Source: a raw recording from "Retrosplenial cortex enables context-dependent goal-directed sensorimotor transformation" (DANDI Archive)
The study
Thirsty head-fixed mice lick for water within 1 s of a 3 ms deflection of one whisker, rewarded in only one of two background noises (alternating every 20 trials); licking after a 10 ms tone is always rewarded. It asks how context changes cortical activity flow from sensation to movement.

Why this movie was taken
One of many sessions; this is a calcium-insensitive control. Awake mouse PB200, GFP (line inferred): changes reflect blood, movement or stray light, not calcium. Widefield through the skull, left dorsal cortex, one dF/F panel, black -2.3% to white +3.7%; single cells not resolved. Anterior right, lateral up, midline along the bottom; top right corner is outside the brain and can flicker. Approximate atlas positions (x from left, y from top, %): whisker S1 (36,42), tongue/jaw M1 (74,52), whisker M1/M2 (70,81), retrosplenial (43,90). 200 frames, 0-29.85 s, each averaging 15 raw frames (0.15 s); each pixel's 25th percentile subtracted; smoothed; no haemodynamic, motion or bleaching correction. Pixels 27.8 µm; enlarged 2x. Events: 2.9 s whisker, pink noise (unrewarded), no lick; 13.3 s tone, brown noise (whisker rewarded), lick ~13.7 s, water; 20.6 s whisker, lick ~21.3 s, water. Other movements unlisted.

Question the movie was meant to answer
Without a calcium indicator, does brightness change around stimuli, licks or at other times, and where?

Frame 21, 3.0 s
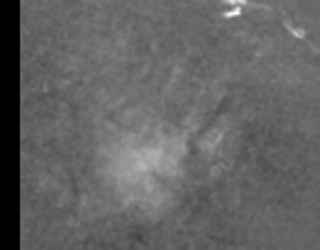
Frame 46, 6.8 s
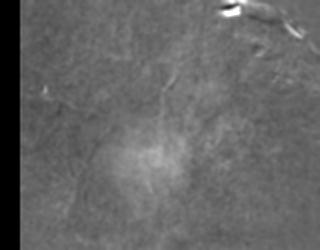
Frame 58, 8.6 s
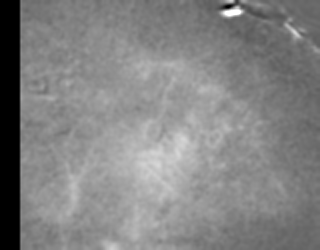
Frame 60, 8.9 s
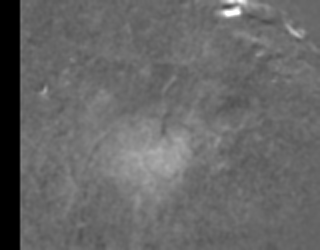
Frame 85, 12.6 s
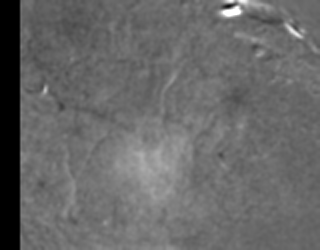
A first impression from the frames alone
A change of background noise probably falls inside this clip and could drive some 'unprompted' events. The whisker deflection at 2.9 s comes in pink noise and the tone at 13.3 s in brown noise. If the clip is continuous, the context switched between them. The notes treat the events in this interval as having no listed cause: the step up near 5.1 s, the displacement at 6.6-6.8 s, the fast global and midline brightening at 8.4-8.9 s, and the displacement at 12.6 s. The 8.4-8.9 s event is the fastest and broadest of these, and an orienting or startle movement to the new sound could produce it. The frames do not show the switch time, so the link is inferred. If it holds, a context switch alone could leave a haemodynamic or motion signature in the very comparison the study makes.

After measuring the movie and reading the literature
Noise switch not shown to cause brightness flickers
The background sound very probably changed between two trials of this control recording, but nothing ties the brief brightening in that gap to the change, and fast unprompted brightenings at least as large occur in recordings where the sound did not change.

What cannot be tested comes first: the time of the noise switch is not in the record, there is no body video, and only two clips contain a switch. The cause is therefore untested. A switch between the 2.9 s pink-noise trial and the 13.3 s brown-noise trial is very probable from the labels.

The mouse carries GFP, so brightness reports blood, movement or light. At 8.4-8.9 s the whole cortex brightens from 0.24 to 1.03% and the midline from about 0 to 1.71%, then both fall back within 0.3 s. The skull edge changes in the same frames, far outside its earlier range. At 6.75 and 12.6 s displacement is clear; the 5.1 s step is weak and has no displacement sign.

The 8.55 s event looks like brain displacement. Its map matches the lick map (r 0.76; at most 0.68 in 13 other quiet rises), 97% of it is gone in 0.45 s, and no dark patch follows. Binning, contiguous excerpting and the fixed baseline could not create it, but without motion correction displacement reads as brightness. That a body movement caused it is inferred.

Is the switch needed? Rises above 0.6% number 1 in 14.2 s of switch intervals and 3 in 22.2 s of constant noise in the same mouse; over all GFP clips, 13 in 62.0 s. At five thresholds there is no excess (P 0.38-0.89). Rises of at least 0.94% occur in 4 of 4 constant-noise movies, two of them GCaMP, where calcium may contribute. Smaller midline-and-edge flickers at 0.15 and 2.85 s precede any switch. The other switch interval shows no such rise from 22.2 s on.

Several measurements go the other way. This is the largest off-task rise in this mouse's two clips: at the 0.75 and 0.9 thresholds the count is 1 against 0. Only 2 of 13 constant-noise GFP events share both the edge change and the lick-like map, and none reverses as fully. Sounds can move mice. So a sound-evoked movement keeps about 18%, and spontaneous movement about 65%.

Movement- and blood-related GFP changes are documented in PMC12119086. The source paper already averages cortex at context transitions, with early auditory and slightly stronger retrosplenial activation towards the unrewarded context; its controls are described for whisker trials. What remains is a control to run: GFP and tdTomato brightness with face video at the switch times.

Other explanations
1. Noise switch evoked a movement (about 18%). For: a switch very probably lies in the interval; 8.55 and 12.6 s, both inside it, are the two off-task rises here most like the lick map with near-complete reversal; sounds of 50-80 dB evoke small movements (PMC9905016, PMC13326863). Against: no switch time; similar smaller flickers at 0.15 and 2.85 s; no rate excess; the other switch interval has no rise >0.6% from 22.2 to 28.3 s (movement after the 20.2 s whisker trial could hide an earlier one).
2. Small unlisted licking or jaw movement (about 7%). For: lick-like map. Against: no lick listed, no later dark patch. It overlaps with the best explanation.
3. Stray light or illumination change (about 6%). For: nearly global. Against: midline/vessel pattern; outside-brain corner flat.
4. Neurovascular response to the sound (about 4%). Against: on/off too fast, no rebound, not an auditory map.
The 5.1 s step has no displacement sign; slow vascular fluctuation or breathing is possible, not tested.

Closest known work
Nearest: PMC12119086 (opened). GFP mice show apparent fluorescence changes of about 1% at locomotion onset, and changes to stimuli, in two-photon and widefield; it names brain movement and blood absorption as possible sources and licking/chewing among the strongest movers of the brain. Same kind of false signal; it favours blood absorption as the main source, whereas this event looks more like displacement; no noise switch in the passages read.
PMC13313688 (source, opened): cortical activity at noise switches; no control-mouse version in the passages read.
PMC9905016 (opened): sounds evoke small stereotyped movements that explain sound-related activity in visual cortex; electrophysiology.
PMC13326863 (opened): spontaneous twitches, and near-identical ones evoked by tones. It supports both readings.
PMC8802326 (abstract only, not opened): fidgeting drives spontaneous neural and haemodynamic signals.
Left as new: only an untested control, GFP/tdTomato brightness averaged at noise switches.

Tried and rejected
Splice or duplicate frames: none found. A common time relative to the trials: main 8.55 s is 5.65 s after the whisker deflection and 4.75 s before the tone; at the matching times in rec_16214412 the largest rises are 0.41 and 0.24. Rate excess in switch intervals at five thresholds and two exclusion windows: P 0.38-0.89, none. Missing dark patch as a test: PB201 at 9.0 s also leaves little (-0.57) and later licks vary (-0.68 after 20.85 s), so its absence is only moderate evidence; the 12.6 s window is contaminated by the 13.7 s lick. Rhythmic origin: weak peaks at 1.2-2 Hz, not identified. Positive control: the same measures find the known events (frame difference 0.75 at 13.5 s, 0.63 at 20.85 s). The first draft's map correlation of 0.85 used 8.25-8.55 s and later lick frames' peak; on the common 0.45 s window it is 0.76, the value used here. RD042 and RD049 carry calcium indicators, so their events are only supporting.

